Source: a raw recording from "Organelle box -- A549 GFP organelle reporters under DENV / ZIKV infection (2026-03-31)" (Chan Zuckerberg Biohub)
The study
Live A549 human lung adenocarcinoma cells, each well carrying one GFP-tagged organelle marker (SEC61B, TOMM20, EEA1, PEX3, CLTA or RAB11A), were imaged in 3D every 6 hours on a spinning-disk confocal, either uninfected (two replicate wells) or infected with Dengue or Zika virus. The collection allows organelles to be compared over time across these conditions.

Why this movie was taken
It is one uninfected control field, well A5, among 18 control, 9 Dengue and 9 Zika fields filmed with this marker. Nobody chose it for what it shows, so it may be uneventful. Left panel: GFP-tagged CLTA, a marker for clathrin-coated vesicles, as a maximum projection that may not span the cells' whole depth (gamma 0.7, fixed contrast; the brightest parts can saturate). Right panel: label-free phase of the same field, one plane. 0.352 µm per pixel. Only 4 frames, at 0, 6, 12 and 18 h after the first; cells can move, divide or detach unseen between them. No virus was added to this well; the archive says filming began a few hours after virus was added to the infected wells. No correction for bleaching, drift or focus was added. Virtual-stain channels are not shown.

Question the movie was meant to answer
In uninfected cells, how is the CLTA signal distributed, and do it, cell shape or cell number change over 18 h?

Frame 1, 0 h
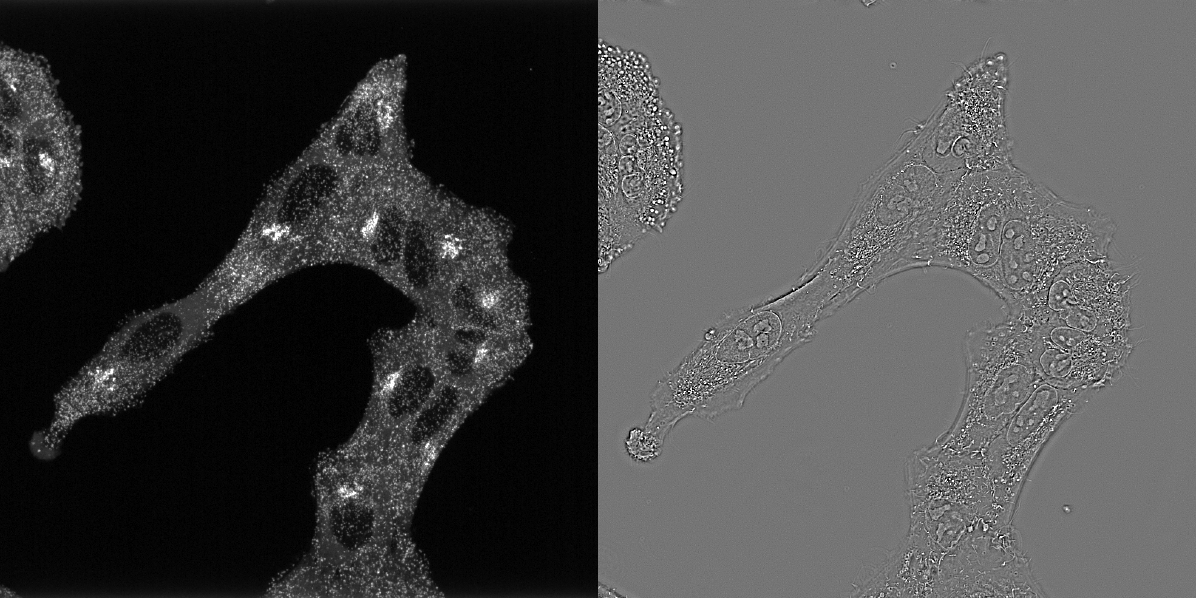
These A549 lung carcinoma cells are running steady clathrin traffic, the baseline against which the infected wells can be compared. CLTA is a light chain of the clathrin triskelion; triskelia assemble from a cytosolic pool into coats that bud vesicles from the plasma membrane, trans-Golgi network (TGN) and endosomes, then disassemble within seconds to minutes. In other work, dengue and Zika viruses commonly enter cells through this route. With 6 h between frames, the movie can report only how clathrin is distributed among these pools, not single budding events.

All three pools seem present now. Fine CLTA puncta cover the cells out to their margins, as expected for coated pits and vesicles, and those overlying the dark nuclei probably sit on the membrane above or below, collapsed by the projection. Most cells also hold a bright cluster beside the nucleus, probably TGN with nearby recycling endosomes, while the dim haze between puncta fits unassembled clathrin.

The cells form a connected, arched strand of roughly a dozen, with a second island at the field edge. They are spread, with smooth concave free edges suggesting tension between adhesions, and intact nuclei with clear nucleoli; none is evidently in mitosis. One outer cell ends in a rounded knob, perhaps a retracting tail or a shed fragment.

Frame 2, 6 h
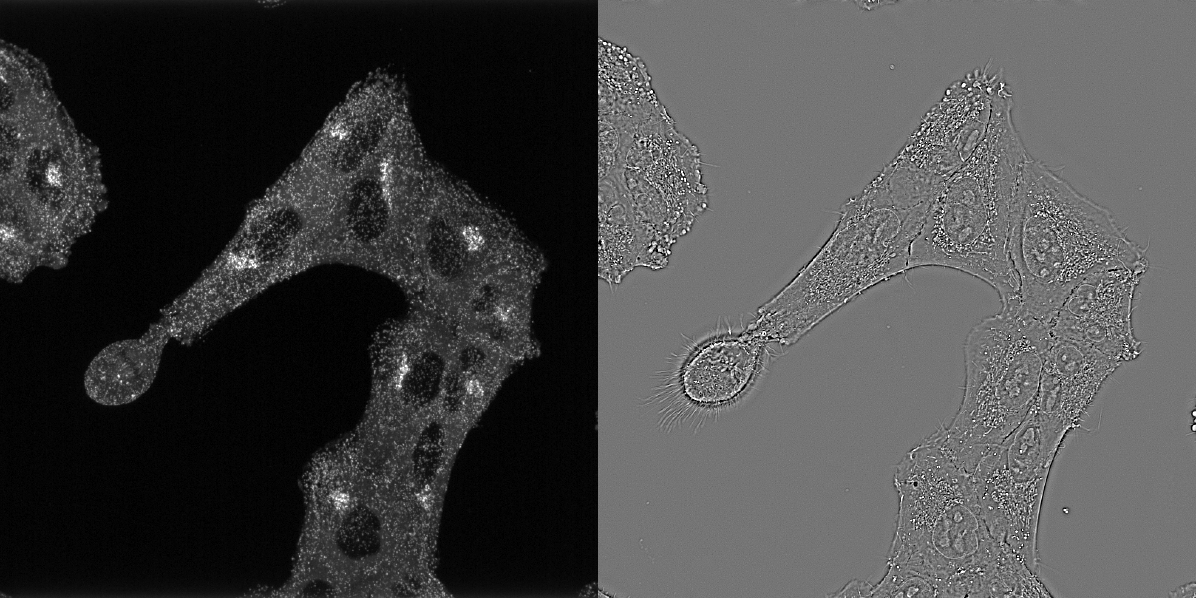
The outermost cell has entered mitosis and has probably aligned its chromosomes at metaphase. Where a spread cell with a clear nucleus and bright juxtanuclear clathrin cluster lay at 0 h, a smooth, rounded cell now hangs from its neighbour by a short neck. It has pulled in its margins, leaving a fringe of fine retraction fibres still anchored to the substrate, as mitotic cells typically do when cortical actomyosin tightens and most adhesions disassemble. The nucleus is gone; in its place short rod-like bodies, probably chromosomes, line up in a band across the cell. CLTA is excluded from that band and brighter as a haze on both sides of it, as expected if clathrin has joined the half-spindles. In HeLa cells, GFP-tagged CLTA at metaphase sits on the spindle with TACC3 and ch-TOG [PMC7875487]. The former cluster has given way to scattered CLTA dots, consistent with mitotic Golgi/TGN dispersal. There is no blebbing and the chromosomes look ordered, so detachment before death is unlikely. The earlier knob is gone from its former place, whether reabsorbed or shed unseen.

The other cells have shifted within the strand, which stays connected. They keep dense puncta and juxtanuclear clusters, so clathrin's interphase distribution is essentially unchanged.

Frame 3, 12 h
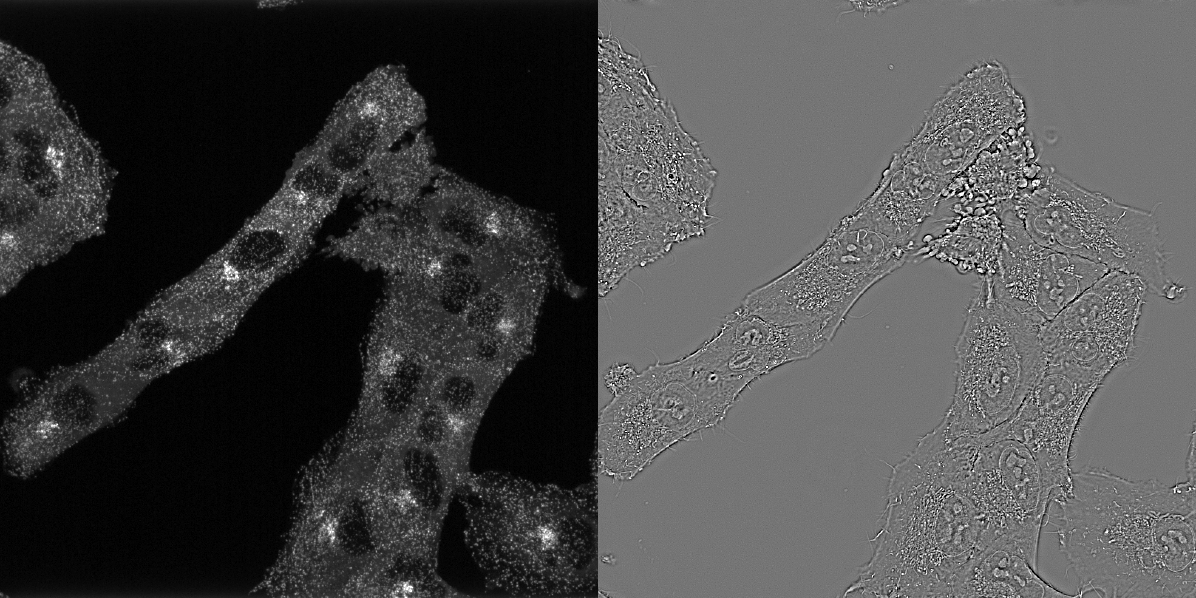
The metaphase cell has very likely divided: two spread cells now form the end of its arm, each with nuclear outlines and a compact juxtanuclear CLTA cluster. That fits Golgi/TGN reassembly and renewed adhesion after division, although cytokinesis happened unseen.

At the top of the arch another cell is very probably caught late in its own division. At 6 h one large cell with a clear nucleus and cluster sat there between its neighbours; now two contracted bodies of similar size, their centres about 27 µm apart, straddle that place. Neither shows a clear nucleus or a compact CLTA cluster, though both keep puncta and haze, as expected before the daughters rebuild nucleus and TGN. Dense membrane blebs crowd the gap between them and their outer margins. In other work, blebs at the poles of dividing cells relieve the pressure made as the actomyosin ring constricts [PMC6933522]. The gaps and fibres toward the neighbours are probably where the cell drew in its margins for mitosis. A dying cell breaking up is the main alternative, but two matched bodies with persistent CLTA fit it less well.

A new spread cell has also reached the strand's lower side, probably by crawling in from outside the field. Elsewhere puncta and juxtanuclear clusters persist.

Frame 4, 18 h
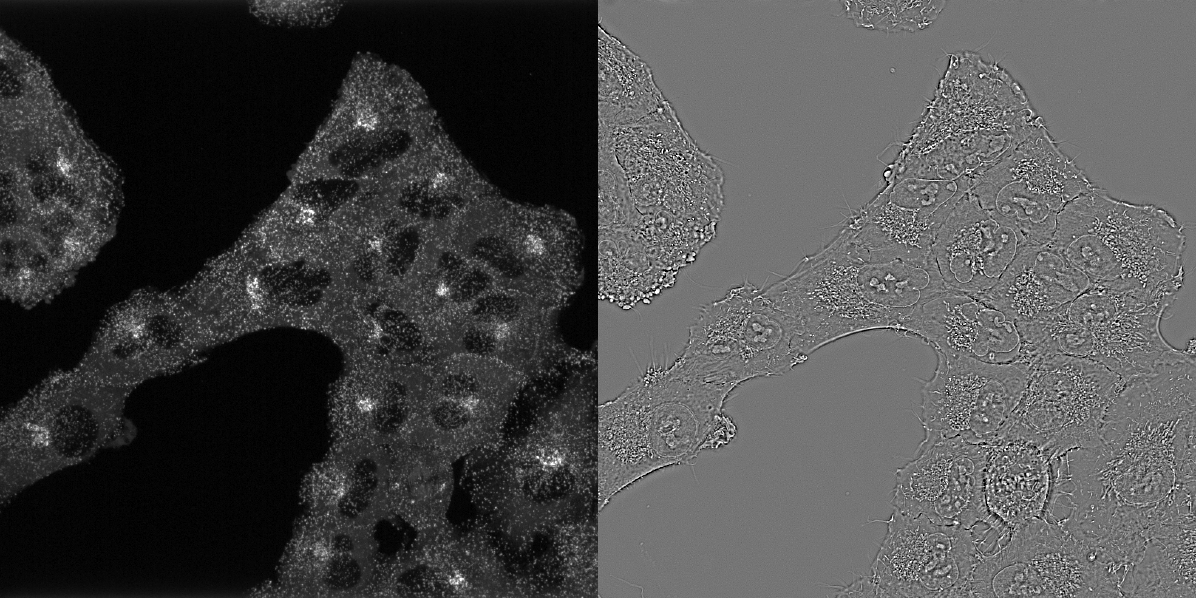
The daughters at the apex have very probably respread. Where two blebbing bodies lay at 12 h, flat cells with clear nuclei and compact juxtanuclear CLTA clusters now fill the region, with a smooth free edge, closed gaps and no blebs. That fits completed division and argues against a dying cell, though neighbours filling a cleared space cannot be excluded without the missing frames. The recovered clusters repeat the cycle seen in the outer arm: clathrin's juxtanuclear pool disperses in mitosis and re-forms afterwards.

The incoming lower cell has also spread against the strand. Its CLTA haze is dimmer than the strand's but its puncta are about as bright, so a thinner cell or a smaller unassembled pool explains it better than simply less reporter.

Lower down, a third cell has rounded, very probably in mitosis, opening gaps beside its neighbours crossed by retraction fibres. It has no dark nucleus or compact cluster; rod-like bodies, probably chromosomes, gather in a band, with faint CLTA haze on either side, possibly clathrin on the half-spindles. Two bright CLTA foci lie near the ends of the band rather than where spindle poles would be, so they are probably vesicles or TGN remnants.

More nuclei now fill the field, through division and probably immigration. Interphase cells keep puncta plus juxtanuclear clusters.

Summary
These A549 cells keep clathrin cycling between a cytosolic pool and coats on the plasma membrane, TGN and endosomes. CLTA-GFP fits that arrangement at every time point: puncta out to the margins, a juxtanuclear cluster in most cells, probably TGN with recycling endosomes, and a dim haze of probably unassembled protein. Single coats last far less than 6 h, so the stable pattern reflects balanced turnover rather than fixed structures.

Around that pattern the cells were dividing. At 0 h they formed a connected arch. At 6 h the outermost cell was in mitosis, probably metaphase, its cluster dispersed; by 12 h two spread cells with recovered clusters lay there. Also at 12 h, the large apex cell had given way to two blebbing bodies without clear nuclei or clusters, very probably daughters late in cytokinesis, and another cell had reached the lower side. By 18 h flat, nucleated cells with clusters filled the apex, and a third cell had rounded, very probably for mitosis.

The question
Partly answered. CLTA is distributed as puncta, juxtanuclear clusters and haze in interphase cells in all four frames, with no lasting rearrangement. Puncta stay about as dense, but clusters and puncta dim: the brightest 1% of the CLTA signal falls by about a third over 18 h. Three other uninfected fields fall by about a quarter, so uncorrected bleaching, focus or cell spreading could explain it, and it cannot be read as clathrin loss. Redistribution is clearest in dividing cells (6, 12, 18 h). Cell shape changes mainly through rounding, blebbing and respreading around division. Cells with visible nuclei in the arch and joining it rise from roughly 11 to 18 by eye, and cell-covered area grows about 1.7-fold, through probable divisions plus immigration; their shares cannot be separated. One field cannot establish typical uninfected behaviour.

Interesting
1. Dividing cells lose the compact CLTA cluster (6, 12, 18 h), and the probable daughters regain it (12, 18 h). At 6 h, and more faintly at 18 h, CLTA haze also brightens on both sides of a band of probable chromosomes, as expected for clathrin on half-spindles. Confidence: high for cluster loss, moderate for spindle clathrin at 6 h, low at 18 h. Test: film every few minutes with DNA, tubulin and TGN markers.

2. The paired bodies at the apex at 12 h bleb densely, both where they face each other and on their outer margins, yet nucleated cells lie there at 18 h. Blebbing may relieve cortical pressure during cytokinesis; a dying cell cleared and replaced by neighbours is the alternative. Confidence: moderate to high for division, low for the cause of blebbing. Test: rapid imaging with DNA, actin and caspase reporters, with and without myosin inhibition.

3. Rounded knobs beside the outer arm (0, 12, 18 h) carry CLTA haze but few puncta, although they look coarse and granular or folded in phase. They may be retracting tails, ruffles or shed fragments with little coat assembly. Confidence: low; they need not be the same object. Test: 3D imaging with membrane dye, viability dye and an AP-2 marker.

